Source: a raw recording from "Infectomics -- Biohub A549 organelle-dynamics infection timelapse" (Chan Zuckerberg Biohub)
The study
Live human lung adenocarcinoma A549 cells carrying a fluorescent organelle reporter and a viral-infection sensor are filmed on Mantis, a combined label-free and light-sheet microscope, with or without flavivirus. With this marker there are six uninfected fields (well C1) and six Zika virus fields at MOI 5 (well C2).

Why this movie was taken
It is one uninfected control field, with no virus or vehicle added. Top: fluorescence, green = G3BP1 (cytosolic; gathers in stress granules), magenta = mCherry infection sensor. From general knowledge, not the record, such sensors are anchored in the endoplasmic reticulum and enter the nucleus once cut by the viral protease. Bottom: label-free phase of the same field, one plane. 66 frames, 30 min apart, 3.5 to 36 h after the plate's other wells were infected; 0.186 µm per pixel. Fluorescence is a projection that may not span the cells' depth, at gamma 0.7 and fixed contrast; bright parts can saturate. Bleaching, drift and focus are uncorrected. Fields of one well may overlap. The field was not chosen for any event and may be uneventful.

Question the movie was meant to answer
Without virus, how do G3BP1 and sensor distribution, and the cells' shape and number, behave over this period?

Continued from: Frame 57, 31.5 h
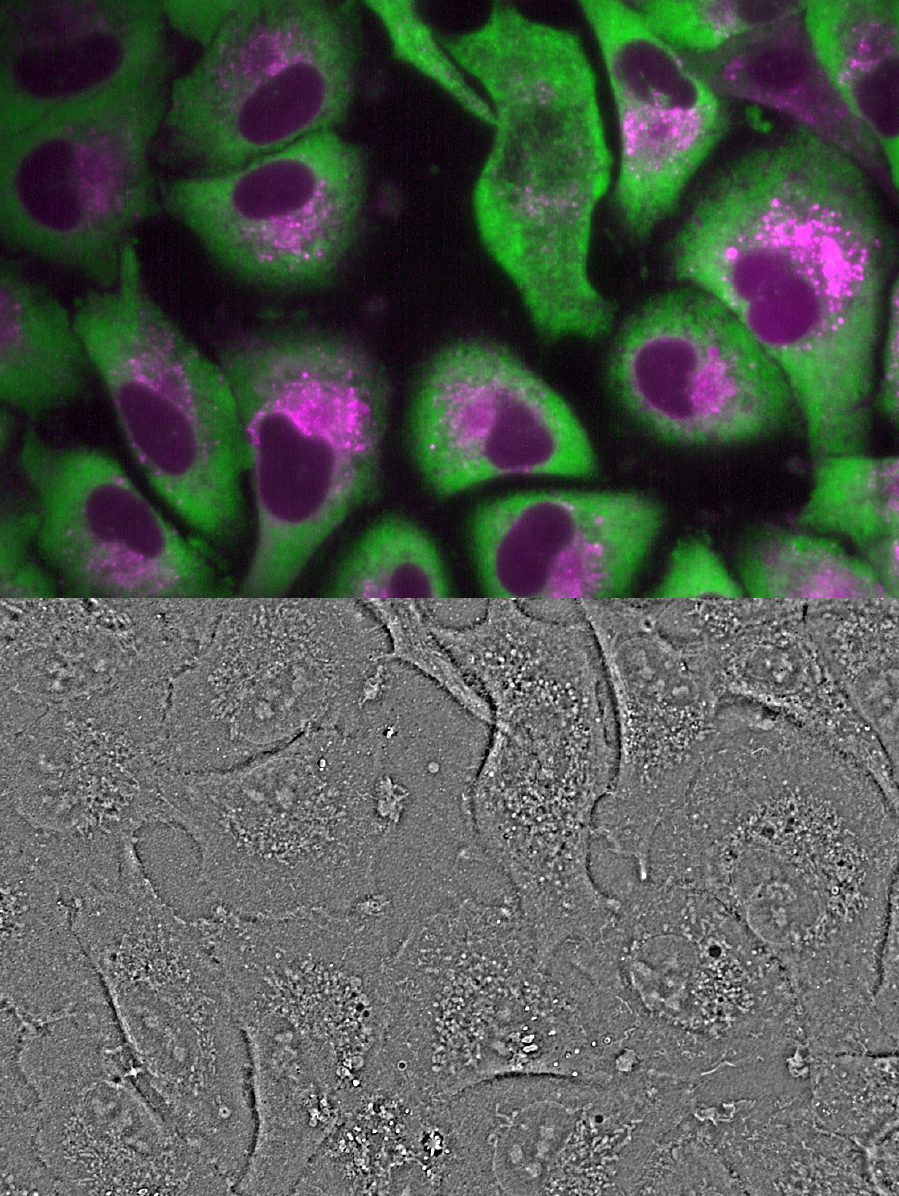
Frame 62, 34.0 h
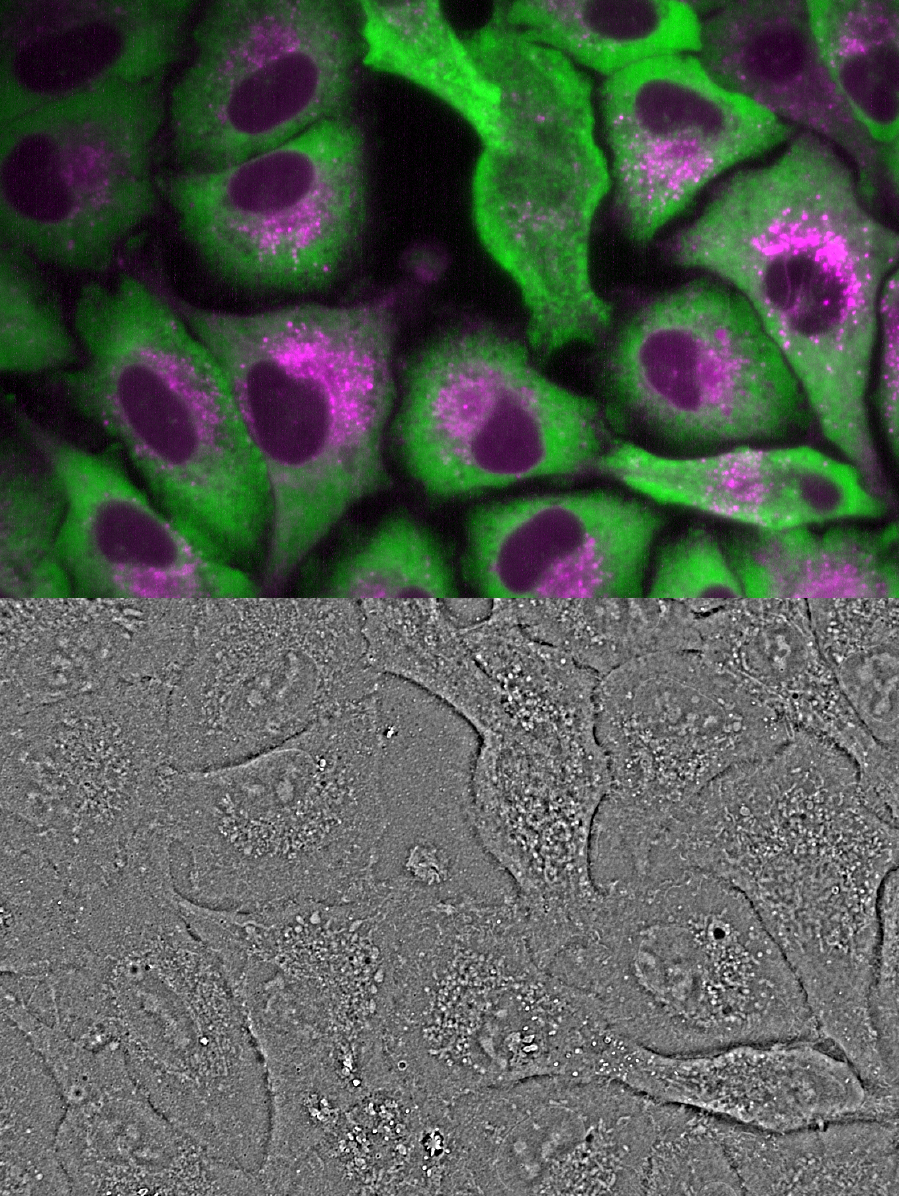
The sensor-rich cell is probably entering mitosis after hours of quiet interphase. Through 33.5 h its nucleus is smooth and sharply bounded; by 34.0 h it is shrunken, dark and mottled, with thread-like sensor signal crossing it, its phase outline is lost, and the cell margin has drawn in. Late prophase or early prometaphase fits best, with ER-derived membrane threading between condensing chromosomes, as in the lobed cell at 22.0 h. Nuclear mCherry drops by about half in 30 min while other nuclei hold steady, and the cytoplasm looks slightly more mCherry-rich, suggesting that a soluble nuclear pool escaped as the envelope opened. That favours leakage over blur or background for much of this cell's baseline, though condensed chromatin could also exclude it.

A G3BP1-rich cell crawls in below from 32.0 h, its sensor cluster ahead of its nucleus, and becomes spindle-shaped in the gap between neighbours. The advancing sensor-rich, G3BP1-poor front has broadened and its nucleus has moved forward.

By 33.0-34.0 h the long-necked cell has narrowed between its neighbours and its nuclear shadow is hardly visible in G3BP1 or phase; thickened cytoplasm over the nucleus remains the likeliest reason. The G3BP1-filled folds in the neighbouring young nucleus shrink as it rounds out.

G3BP1 forms no distinct stress granules, and other nuclei show no sustained sensor rise.

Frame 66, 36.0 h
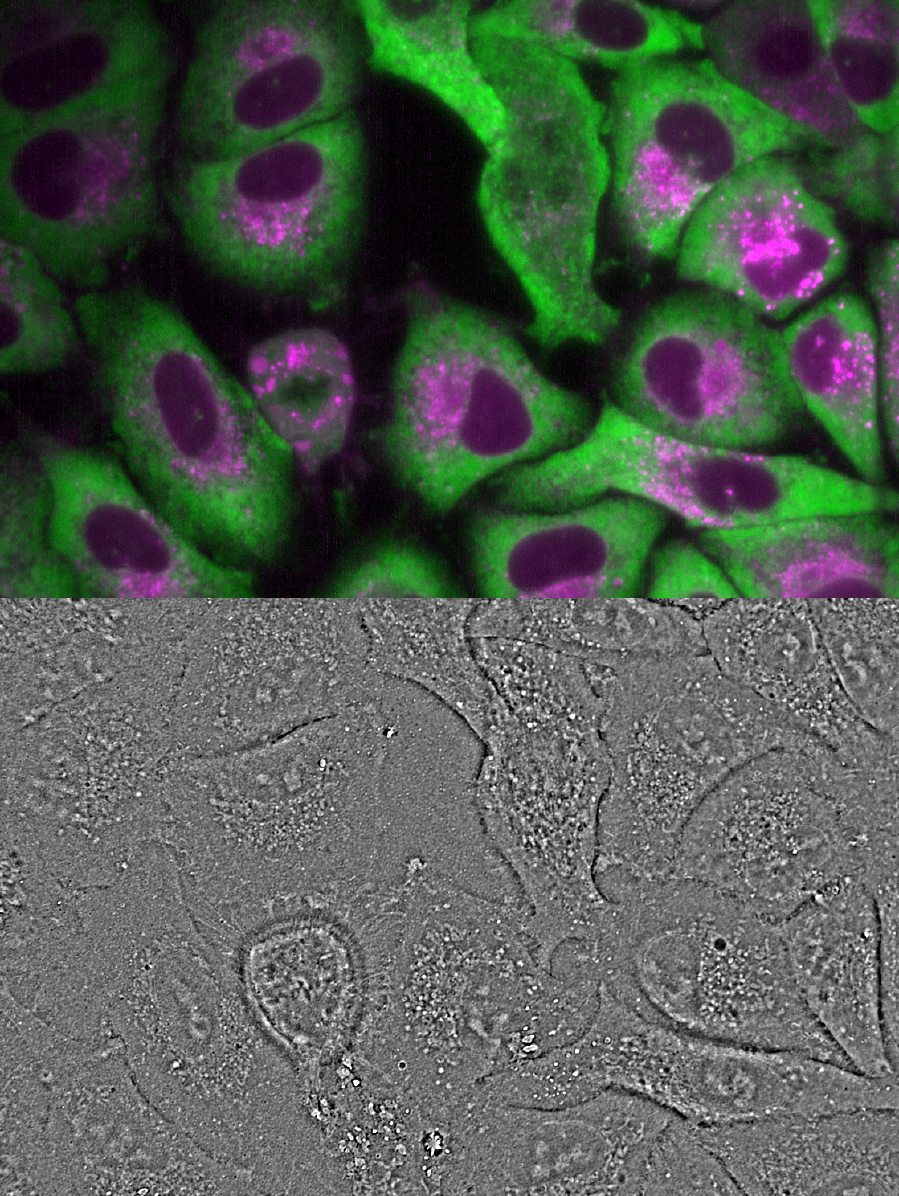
The sensor-rich cell completes mitosis, supporting the earlier prophase-prometaphase reading. By 34.5 h its chromosomes form a dark metaphase plate in a G3BP1-filled zone ringed by puncta; the spindle probably excludes these large organelles. By 35.0 h two daughters lie across the former plate, so anaphase and cleavage took under 30 min. Their nuclei then enlarge, and nuclear mCherry returns by 36.0 h, most clearly in the lower daughter. Re-import of a small soluble pool would explain this and supports leakage without protease. The upper daughter seems to inherit more puncta.

The advancing sensor-rich, G3BP1-poor cell abandons its broad front and rounds between 35.5 and 36.0 h. G3BP1 enters its centre around a dark chromosome-like bar, with sensor clumps outside, so prometaphase or metaphase fits best. The spindle-shaped cell extends an arm into the gap, its nucleus following.

G3BP1 ends diffuse, without stress granules: uninfected cells kept moving and dividing, with no sustained nuclear sensor rise.

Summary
Uninfected A549 cells combine crawling, which depends on shifting actin assembly at their edges, with cell-cycle progression. From 3.5 to about 18 h they ruffled, extended and withdrew arms, and took up probable macropinosomes. Edges often quieted where cells met, as when the lobed cell reached the sensor-rich neighbour at 13.0-14.5 h. Cell number in view then changed only by traffic.

Division in this field began at 19.0 h. Daughters were seen or inferred at 19.5, 22.0, 23.0, 25.5, 26.5, 30.0 (two pairs) and 35.0 h, and another cell was in mitosis at 36.0 h. Rounding and cleavage were fast, often within one or two frames. Respreading, nuclear growth and regrouping of sensor membranes took an hour or more. G3BP1 entered the former nuclear space at envelope breakdown and was excluded again afterwards, but never condensed into distinct stress granules. Sensor puncta clustered beside nuclei, moved with cell polarity and were shared between daughters. As the field filled, the long-necked cell narrowed and its G3BP1-dark nucleus faded from view (27-34 h), probably beneath thickening cytoplasm.

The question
The movie answers this clearly for gross behaviour and partly for the molecular readouts. G3BP1 stayed without distinct granules from 3.5 to 36.0 h, even in dividing cells. Nuclear mCherry stayed at a low, cell-dependent baseline. The lobed nucleus rose modestly before mitosis, overlap of puncta with young nuclei (26.5, 30.0 h) cleared as the cells flattened, and sensor mixing in mitosis (22.0-23.0 and 34.0-36.0 h) reversed. Shared brightness steps at 9.5 and 18.5 h also appear in empty background, so they are in the imaging. By contrast, in a Zika-infected field filmed the same way, many nuclei fill brightly with mCherry from about 17 h, and a few later cells carry sharp G3BP1 dots; neither was seen here. Cells stayed spread and motile, and roughly a dozen partly visible at 3.5 h became a little over twenty by 36.0 h, through division and traffic, with no death seen. Half-hour sampling, a partial-depth projection, saturation and the 26.0 h dropout leave small, brief granules and slow intensity changes unresolved. One field cannot represent the well.

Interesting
1. The absence of division before 19 h is local to this field. In two other fields of the same well, cells round and give daughters from about 5.5-8 h, and again at 10-11 h and near 17 h. Chance among a dozen cells is the simplest explanation, rather than recovery from plating or synchrony; counting mitoses in all six control fields with a FUCCI cell-cycle reporter would settle it.

2. The sensor seems to leak a soluble nuclear pool without protease. Nuclear mCherry fell by a third to a half as two cells entered mitosis (lobed cell, 22.0 h; sensor-rich cell, 34.0 h) and returned to about the mother's level, not above it, in the daughters that could be read. The sensor-poor long-necked cell had a notably dark nucleus at 24.5 h. Confidence is moderate, since chromatin exclusion and cell thickness also matter. A related ER-tethered flavivirus reporter in U2OS cells did not move to the nucleus without virus (PMC9640912), so the leak may be specific to this construct or cell line. Test with an uncleavable sensor, blots for free mCherry, and nuclear signal scaled to expression. Infection calls would then need per-cell baselines and mitosis exclusion.

3. The lobed or double nucleus passed through mitosis, with one chromosome band at 22.5 h, into two cells with one nucleus each (23.0 h). This could reset a misshapen nucleus, or make tetraploid daughters if the cell was binucleate. The outcome is fairly sure, ploidy unknown; test with a histone marker, lamin staining and DNA content.

